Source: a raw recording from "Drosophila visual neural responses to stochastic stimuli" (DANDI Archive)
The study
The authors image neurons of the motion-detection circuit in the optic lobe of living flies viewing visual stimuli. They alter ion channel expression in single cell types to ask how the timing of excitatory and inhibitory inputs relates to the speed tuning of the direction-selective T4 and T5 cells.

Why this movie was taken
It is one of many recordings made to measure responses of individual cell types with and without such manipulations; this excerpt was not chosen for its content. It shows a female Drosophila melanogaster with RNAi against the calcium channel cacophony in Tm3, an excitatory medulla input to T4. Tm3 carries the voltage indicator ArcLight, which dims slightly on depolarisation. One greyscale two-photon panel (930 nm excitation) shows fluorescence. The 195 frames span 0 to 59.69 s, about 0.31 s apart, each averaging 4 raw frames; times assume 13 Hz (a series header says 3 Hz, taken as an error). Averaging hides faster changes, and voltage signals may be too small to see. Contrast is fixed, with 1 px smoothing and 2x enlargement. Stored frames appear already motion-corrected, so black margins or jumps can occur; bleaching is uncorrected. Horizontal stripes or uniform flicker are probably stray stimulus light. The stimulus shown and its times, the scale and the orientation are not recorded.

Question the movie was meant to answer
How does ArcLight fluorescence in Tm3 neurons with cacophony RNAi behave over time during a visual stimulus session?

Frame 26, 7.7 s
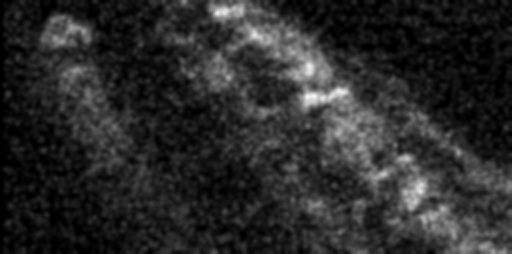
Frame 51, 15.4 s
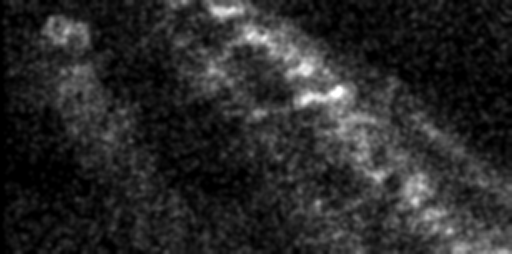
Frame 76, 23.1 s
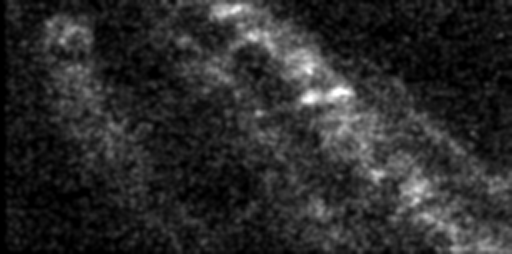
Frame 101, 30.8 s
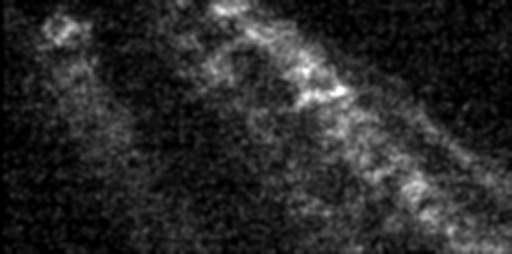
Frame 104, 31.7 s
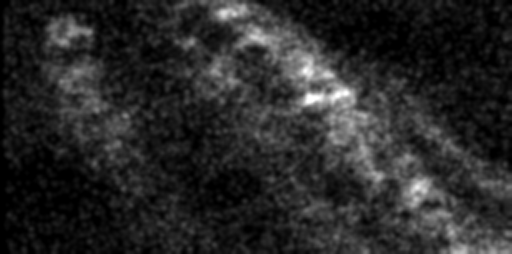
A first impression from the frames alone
Repeated dimming about every 10 s, despite cacophony knockdown in Tm3. The notes' measurements place dips at about 6.5-7.4, 16-17.2, 26.5-28.0, 36.6, 46.5-48.3 and 57.2-57.8 s, roughly 33 stored frames apart, with the arbors keeping their arrangement. ArcLight dims on depolarisation, so a graded visual response to a repeated stimulus is the best reading. It would mean visual drive still reaches Tm3 when its own presynaptic calcium channel is reduced, as expected if L1 and other inputs are intact. Stimulus times are missing, and stimulus-linked movement in depth could add to the dips. The interval in seconds also depends on the assumed 13 Hz rate.

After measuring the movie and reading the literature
Fluorescence dips when the visual flicker stops
In one fly, labelled Tm3 tissue dimmed by about 6% just after each of six bursts of flickering stray light ended, but only two of four other flies with readable timing dimmed on average, and it is untested whether voltage or tissue movement caused it.

First, what is missing. Whether the dimming is voltage needs an inert membrane label, a stimulus log and a control fly. None is available: the only control has no recoverable timing and the source paper could not be opened. Two of four other flies with readable timing show no effect.

What is seen is a dip in ArcLight fluorescence of Tm3 tissue, less regular than first described. The six deepest minima run from -8.1% to -1.8%; two are slight, and the 36.6 s dip is one frame.

Its timing can be judged because dark background rows carry stray light whose stripes are strong about 5 s and weak about 5 s, every 10.2 s at 13 Hz. That pattern beats shuffled data in this movie and four others. In this fly, upper-band fluorescence falls at the end of the strong epoch in 6 of 6 cycles, mean -5.75%, p=0.0003, whatever window is used and whichever cycle is left out. Twelve of 23 tiles dim and none brighten. Background does not fall. The less favourable measures: only 4 of 6 cycles in the lower band; p=0.03 and a phase test of p=0.21 over all bright pixels; a poorly reproducible map.

Cause is untested. ArcLight dims on depolarisation, so an offset depolarisation is possible. Yet the rings and deep arbor dim as much as the band, and rec_15982464 dims above while brightening lower right, as tilt or different visual-field positions might give. I found no excess displacement, tilt or blur, but simulated small movements also escaped these tests. I give voltage and movement 40% each.

Processing could contribute. Four-frame averaging cannot create a dip of several frames, but it hides fast responses and may alias flicker; square and sine envelopes fit almost equally. Stored motion correction hides sideways movement and cannot correct depth. The clip is 780 of 8498 raw frames, only six cycles, and one optical plane.

The cacophony claim adds little even if voltage is right: visual drive reaches Tm3 upstream of its own release channel, so survival is expected (established knowledge).

The nearest work opened shows ArcLight flash responses in fly L2. What is left as new is a slow epoch-end dip in Tm3, in 1 fly clearly and 2 of 4 others partly; the unread source may already explain it. Averaging the full recording on the recovered schedule would be the next test.

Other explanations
Stimulus-linked movement in depth or tilt, about 40%. For: compartments dim together; rec_15982464 dims above and brightens lower right, with image similarity falling 0.82 SD. Against: displacement 0.22 px and tile spread 0.21 px here lie within sham ranges 0.14-0.33 and 0.19-0.38; image does not blur (+0.026, sham up to 0.026). These tests are weak: an injected 0.5 px shear also fell within the sham range, and texture swaps below 20% were missed. Movement already removed by registration is invisible.
Chance or choice of window and region, about 15%. For: six cycles, several windows, p=0.21 in one test. Against: 6 of 6 cycles in every window; p=0.0005 over tiles.
Stray light or detector effect, about 5%. For: light follows the schedule. Against: flicker on-off background difference 0.01%, background +0.66% after offset, while tissue falls about 14 counts.
Bleaching and saturation excluded as the cause.

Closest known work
Nearest opened: PMC5584994, two-photon ArcLight and ASAP responses of fly L2 terminals to alternating 300 ms dark and light flashes. Same indicator and visual system. Different: Tm3, knockdown, a 1-2 s dip at the end of a 5 s epoch; only that last item is left as new, in one fly plus partial repeats.
PMC12214772 (opened): brain movement alters even calcium-insensitive fluorescence in fly larvae; same rival, different preparation.
PMC8637050 (opened): ArcLight dims on depolarisation in fly projection neurons; drug stimulus.
PMC7485980 (opened): ArcLight in T1, no serotonin effect; not a visual-offset test.
PMC11450186, PMC13211874 (opened): word searches gave no Tm3 ArcLight result.
PMC9474608 (source), PMC7003801, PMC5606228: tried, not available; PMC7003801 (contrast adaptation) could well contain a related effect.

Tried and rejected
Periodicity from the band alone: too weak. Correlation with rolling background variability: 0.26. Later window over all bright pixels: p=0.03, phase-variance p=0.21. Residual-structure and displacement tests for movement: no excess, but insensitive. Earlier statement that the control brightens: withdrawn, its schedule is not recoverable. Response during stimulation: rejected, the dip follows it. A smooth beat between scan and flicker instead of epochs: square wave fits only slightly better than sine (0.72 v 0.69), so sharp epochs are not proven.

